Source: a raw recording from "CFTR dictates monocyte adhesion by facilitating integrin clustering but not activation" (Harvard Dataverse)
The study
The authors ask how CFTR, the channel mutated in cystic fibrosis, affects monocyte adhesion and the integrins involved. In this assay monocytes are perfused through a chamber that the paper describes as coated with P-selectin and ICAM-1.

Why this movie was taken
It is one of many fields recorded on three days, with or without the chemokine CCL2 and with 0, 10 or 50 uM CFTR inhibitor, to compare conditions. Here the inhibitor is 10 uM (compound and timing not recorded) and CCL2 is absent (inferred from the folder label). The source of the cells is not recorded. Single transmitted-light view with DIC-like relief; nothing is fluorescently labelled, so integrins cannot be seen. Dark bands at top or bottom appear to be the channel walls. Flow runs right to left (inferred). 30 raw frames, about 0.1 s apart (inferred), covering 2.9 s; about 0.97 um per pixel (inferred), field about 0.5 mm wide. Shear stress and time since perfusion began are unknown. "Adherence" names the assay, not each cell's behaviour. Cell density differs between fields, and the clip is very short.

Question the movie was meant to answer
How do monocytes treated with CFTR inhibitor, without CCL2, behave on the coated surface under flow?

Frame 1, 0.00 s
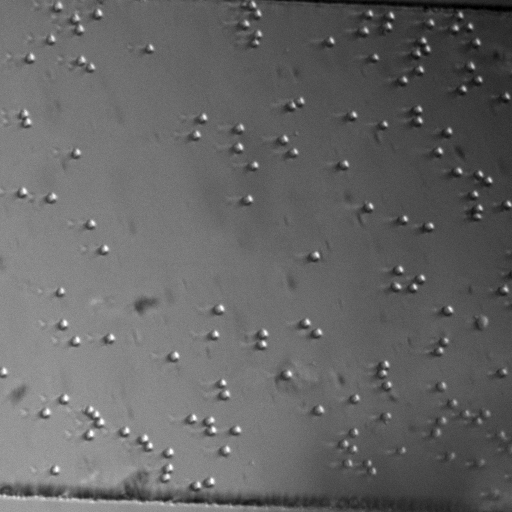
The system is a set of monocytes carried by flow over a surface that stands in for inflamed endothelium. In other work, PSGL-1 on the monocyte binds P-selectin with fast, force-loaded bonds, so captured cells roll slowly instead of being swept past. ICAM-1 is the ligand for β2 integrins (LFA-1, Mac-1), which hold weakly while bent and inactive and arrest the cell once activated. CCL2, acting through CCR2, normally supplies that activating signal (PMC13685610), although in neutrophils PSGL-1 engagement can itself activate nearby β2 integrin (PMC9692129). CCL2 is absent here, so the movie asks whether monocytes given 10 µM CFTR inhibitor roll, stop or detach without it.

Well over a hundred monocytes are near the coated wall, most sharply focused in one plane, which suits cells captured on the substrate or just above it. Nearly all are compact and round, roughly 10 µm across, with no leading edge, so if any of these have arrested they have not yet flattened or begun to crawl. One broader, lower-contrast cell near the upstream edge may be flattened, damaged or at another focal depth. Many sit in pairs or short strings, possibly because bound monocytes catch passing ones or slow them in their wake, though chance crowding could do the same. The faint copy beside many cells is probably an optical ghost, not a membrane tether. One frame cannot separate rolling from arrest.

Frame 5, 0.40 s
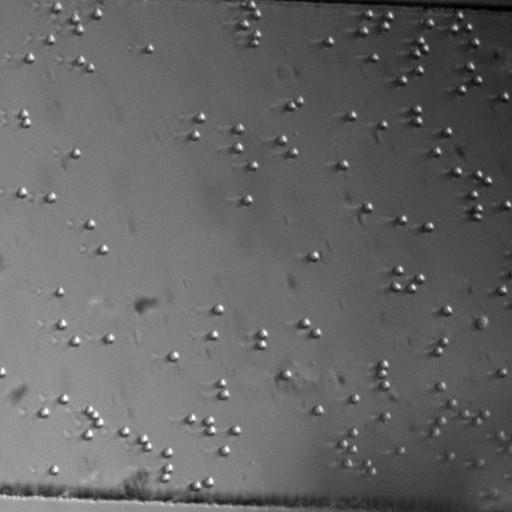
Nearly all of these monocytes are already creeping downstream along the wall, which fits selectin-type slow rolling. In 0.4 s the typical cell advances only about 0.5 µm, little more than 1 µm/s, but the shift is in the inferred flow direction in almost every cell while fixed marks on the surface stay put, so it is not stage drift. A few go further: one near the upper wall moves about 2.3 µm and pulls ahead of its close neighbour, which moves about 1 µm. In a near-touching stack in the lower half of the channel, one cell moves about 2 µm while the next shifts only 0.2 µm. The fastest travel at roughly 5–6 µm/s.

Such unequal speeds between neighbours, under presumably similar shear, suggest that each cell's own bonds set its pace. Probably PSGL-1–P-selectin bonds break at the trailing edge and re-form ahead, perhaps with some braking by integrin on ICAM-1. I see no clear detachment or new capture, and the round cells remain round. Whether the inhibitor contributes cannot be judged without the untreated fields.

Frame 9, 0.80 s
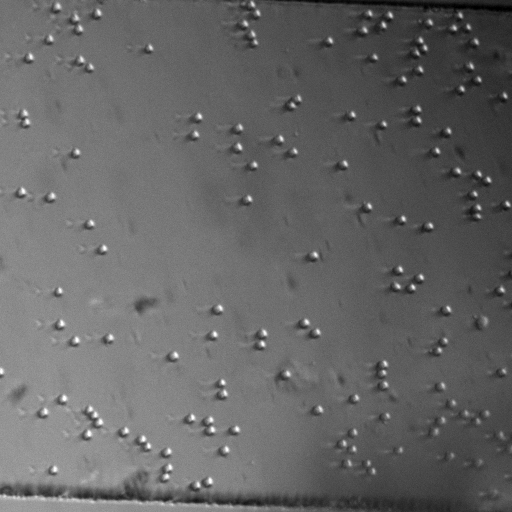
The monocytes keep rolling slowly, and one shows a brief loss of grip. In a cluster at the upper wall, a cell advances about 5 µm in 0.4 s (roughly 13 µm/s) and passes the cell touching it, which moves about 0.5 µm. About 2.9 µm of that comes in a single 0.1 s step between 0.6 and 0.7 s, after which it slows again. Several load-bearing bonds probably failed close together and the next ones, or contact with the neighbour, took the load.

Others move more evenly. In the upper half of the channel, one monocyte covers about 3 µm in steps of 0.6–0.8 µm, while its neighbour across the flow moves less than 1 µm. Even steps suggest load shared among several P-selectin bonds turning over, though 0.1 s sampling could miss brief pauses.

In one touching pair, the upstream cell moves about 2 µm, mainly after 0.6 s, shifting slightly across the flow while its partner moves about 0.3 µm. It is probably being deflected around a better-anchored neighbour, so contact as well as adhesion may shape some paths.

The slow majority, at about 0.6 µm per 0.4 s, could be braked by integrin or by many selectin bonds; the movie cannot tell these apart. I see no clear detachment, new capture or spreading.

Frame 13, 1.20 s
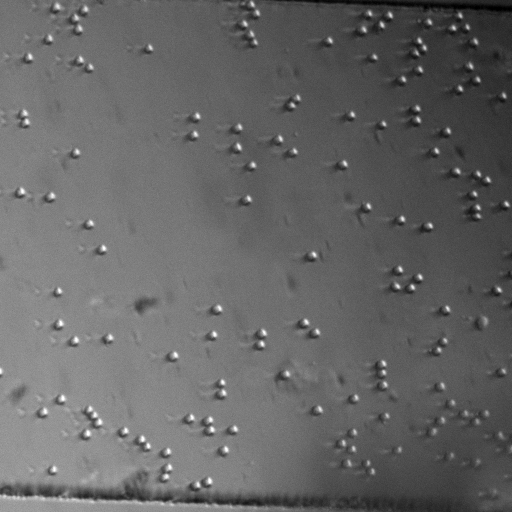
One monocyte near the upper wall abruptly loses its grip and is caught again. It sits still at 0.8 s; at 0.9 s it appears faintly at both its old and its new place, joined by a smear; by 1.0 s it rests about 13 µm downstream, roughly one cell diameter, against a slower neighbour, where it stays. The whole hop therefore took 0.1 s or less, well over 100 µm/s, far faster than rolling. Its load-bearing bonds probably failed almost together, and new P-selectin bonds, or contact with the neighbour, stopped it. The blurred image at both positions favours one cell over a coincidental detachment and capture of two.

Elsewhere the monocytes creep. A cell at the upstream edge covers about 3 µm in unequal steps, the largest just over 1 µm between 1.0 and 1.1 s, so one cell's speed varies as its bonds turn over.

Most other cells shift about 0.5 µm downstream, and a minority 1–2 µm, while surface marks stay fixed, so the population is probably rolling at about 1–2 µm/s rather than arrested. None visibly spreads, and firm integrin-mediated arrest remains unproven.

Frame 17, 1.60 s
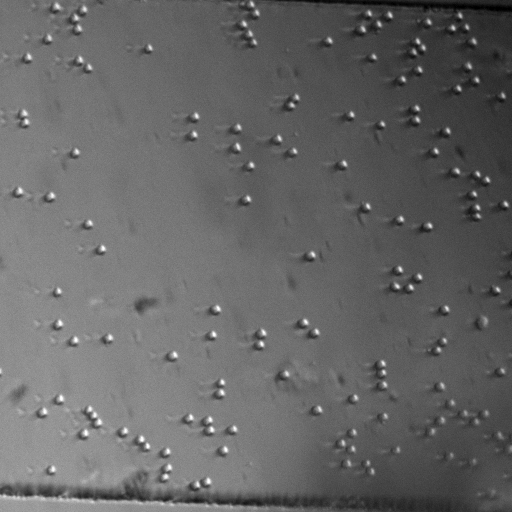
Bond turnover keeps carrying the monocytes slowly downstream, with no repeat of the abrupt release I described earlier. The fastest mover, a fainter cell near the lower wall toward the upstream edge, covers about 4 µm in 0.4 s (roughly 9 µm/s), and one in a cluster at the upper wall about 3 µm (7 µm/s). Near the lower wall, another advances about 2 µm, slowing from 0.8 to 0.3 µm per 0.1 s, while the string of three cells next to it stays within about half a micrometre. Such graded progress fits selectin-type rolling, with new P-selectin bonds probably forming ahead as trailing ones break.

The slowest monocytes, including two isolated cells near the upper wall, advance only about 0.3 µm. A neighbour is therefore not needed to hold a cell back. These cells may have more selectin bonds, or some β2 integrin may brake on ICAM-1 without added CCL2; a pause between rolling steps would look much the same over 0.4 s. I see no clear capture, detachment or spreading.

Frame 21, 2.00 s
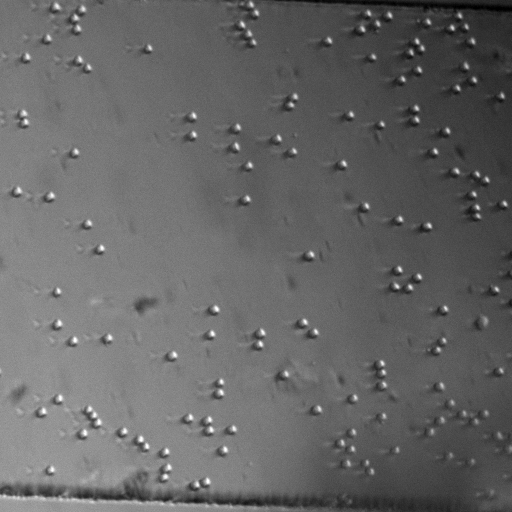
Bond turnover still sets a different pace for each monocyte, and no cell is released abruptly in this interval. In a pair lying across the flow from each other, without touching, in the upper half of the channel, one cell hardly moves until 1.7 s and then advances about 2.4 µm over the next 0.3 s, while its partner shifts by about 0.6 µm. Cells this close should feel similar shear, so a local difference in bonding is the likelier cause: probably some trailing P-selectin bonds broke and the next ones took the load a fraction of a second later.

In a cluster near the upper wall, another monocyte advances about 3 µm (roughly 7 µm/s), while the cell touching it moves about 1 µm. Two nearby cells toward the upstream edge also creep about 3 µm.

Isolated mid-channel cells creep too, several by about 1 µm and the slower ones by about half that, while the surface marks stay fixed. Slow rolling is therefore not confined to clusters. Integrin could be braking these cells, but none of them is shown to be arrested. I see no clear capture, detachment or spreading.

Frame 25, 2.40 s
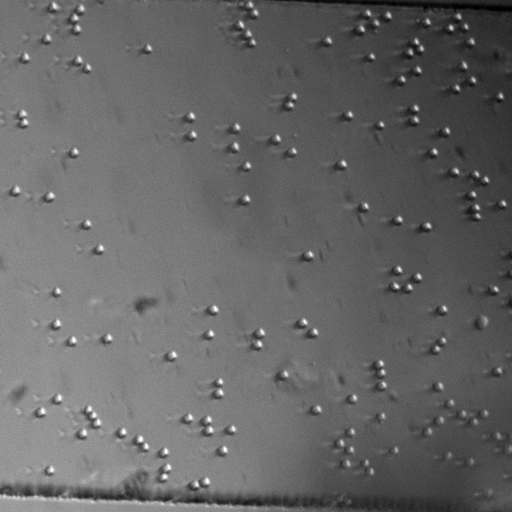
The captured monocytes keep their grip on the coated surface, and nearly all of the motion is slow creep, about 0.6 µm per 0.4 s in the typical cell. The fastest clear movers advance only 2–2.5 µm (about 6 µm/s). In the upper part of the channel, one cell advances nearly 2 µm while the cell beside it across the flow, slightly nearer mid-channel, shifts less than half a micrometre. This unevenness again points to each cell's own bonds, probably P-selectin bonds turning over at different rates.

One monocyte that has been creeping along the downstream edge finishes leaving the field by about 2.4 s, still at rolling speed. I see no abrupt release or clear capture, so the near-wall population looks steady over this interval. The single large release seen earlier therefore seems uncommon, which would fit load shared among several bonds, though the clip is too short to estimate a rate.

The string of three near the lower wall still advances only 0.3–0.5 µm. Many selectin bonds could slow such cells as well as integrin. The round cells remain round, with no visible spreading.

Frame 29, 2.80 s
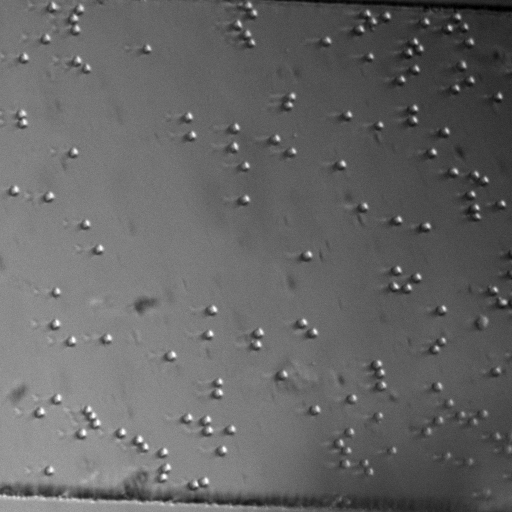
A faster monocyte joins the near-wall population from upstream, the clearest event since the earlier release. Its rim crosses the upstream edge of the field by about 2.5 s, and it covers at least 9 µm between 2.6 and 2.8 s, moving downstream and toward the lower wall. Its step in the last 0.1 s, about 2.5 µm, is roughly a third of the one before, so it is probably being slowed by new P-selectin bonds. It could equally be a captured cell that slipped and is regaining its grip, or one braked by the cells around it. Its entry alone is not proof of fresh capture.

The others keep creeping at their own pace. In a stack of three near-touching cells in the lower half of the channel, one end cell moves about 2 µm (5 µm/s) and its partners about 0.5 µm or less. I see no clear detachment or spreading.

Over 2.8 s, the round monocytes have all advanced, typically by about 4 µm, so without CCL2 they roll slowly rather than stop. Integrin may still contribute to the braking, firm arrest is not seen in them, and any inhibitor effect needs the untreated fields.

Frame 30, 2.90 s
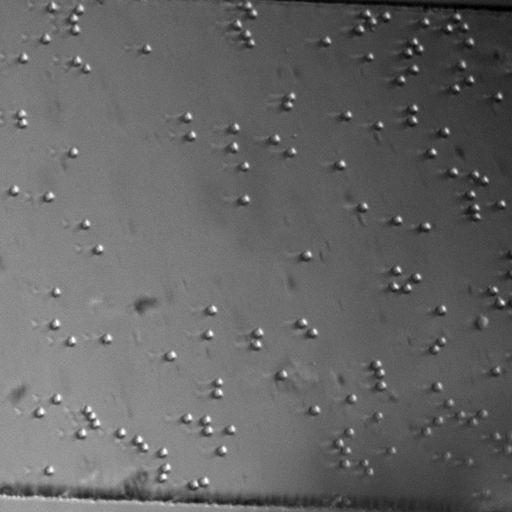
The monocyte that joined from upstream is still giving ground, but the surface has not lost it: it moves another 1.5 µm or so downstream in 0.1 s (about 15 µm/s), slower than in the step before, and its outline, smeared at 2.80 s, is now sharper. Probably P-selectin bonds are taking up load, or it is braking against the cells around it; whether it settles into slow rolling lies beyond the clip.

The other monocytes creep on, nearly all by less than half a micrometre and none by more than about 1.3 µm, near the limit of what 0.1 s can resolve, with no clear release.

Near the newcomer, the broader, lower-contrast cell has not moved, unlike the round cells around it. It may be a flattened, integrin-anchored monocyte, but a damaged cell or one at another focal depth would look similar, so it does not establish integrin arrest without CCL2.

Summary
Monocytes flow over a surface reported to carry P-selectin and ICAM-1. In other work, short-lived PSGL-1–P-selectin bonds let captured cells roll, while activated β2 integrins slow the rolling and arrest them on ICAM-1 (PMC9692129). Here well over a hundred cells sit near the wall at 0.00 s, nearly all still there at 2.90 s.

Every round monocyte that could be followed through the clip (134) creeps downstream while surface marks stay fixed, by about 4.5 µm in the typical cell. Even the string of three near the lower wall advances 2–4 µm. The monocytes therefore roll very slowly, mostly at 0.7–3 µm/s, with the fastest sustained movers averaging about 5 µm/s. Bond turnover is the probable mechanism.

Between 0.6 and 0.7 s one monocyte slipped about 3 µm. Between 0.8 and 1.0 s another, near the upper wall, lost its grip and was caught about 13 µm downstream, in a hop of 0.1 s or less. One rolled out of the downstream edge by about 2.4 s. Another entered from upstream at about 2.5 s and was slowing by 2.90 s. No cell visibly spread during the clip.

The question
Partly answered. Without CCL2, monocytes in the 10 µM inhibitor condition stay on the surface and roll slowly, at unequal speeds; none of the round cells followed is firmly arrested. The 0.00 and 2.90 s frames show this best, because most displacements are too small to judge by eye over 0.4 s. The frames around 0.8–1.0 s show the largest slip.

The movie alone cannot say whether the inhibitor changed anything or which integrin, if any, contributes. In companion fields, cells without CCL2 also roll, at a typical 1.8 µm/s with inhibitor and 1.9 and 3.8 µm/s in two untreated fields, so untreated fields differ too much among themselves to assign the difference to the inhibitor. In one untreated field with CCL2, about nine in ten cells did not move, which shows what arrest looks like and that it is missing here. A firm answer needs many fields, with and without CCL2, matched for shear, density and time, plus longer recordings.

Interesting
1. Neighbours keep different speeds. In one pair in the upper half of the channel, one monocyte moves about 15 µm in 2.9 s and the other about 4.5 µm. Cells may differ in PSGL-1 or integrin state, or the coating may be patchy. I am confident of the difference, not the cause. Test: see whether successive cells slow at the same spots, stain PSGL-1, and block β2 integrins or omit ICAM-1.

2. A touching pair pivots. From 0.00 to 2.90 s, the upstream monocyte advances about 9 µm and its partner 3.5 µm, swinging around it until they lie nearly side by side across the flow. This could be deflection or cell–cell adhesion, possibly through PSGL-1 and L-selectin. The motion is clear; adhesion is a guess. Test: block L-selectin and compare pair lifetimes.

3. One broad, low-contrast cell stays fixed while the round cells creep. It may be spread through integrin, or damaged. Confidence is low. Test: viability dye, focusing through depth, longer imaging and integrin blockade.

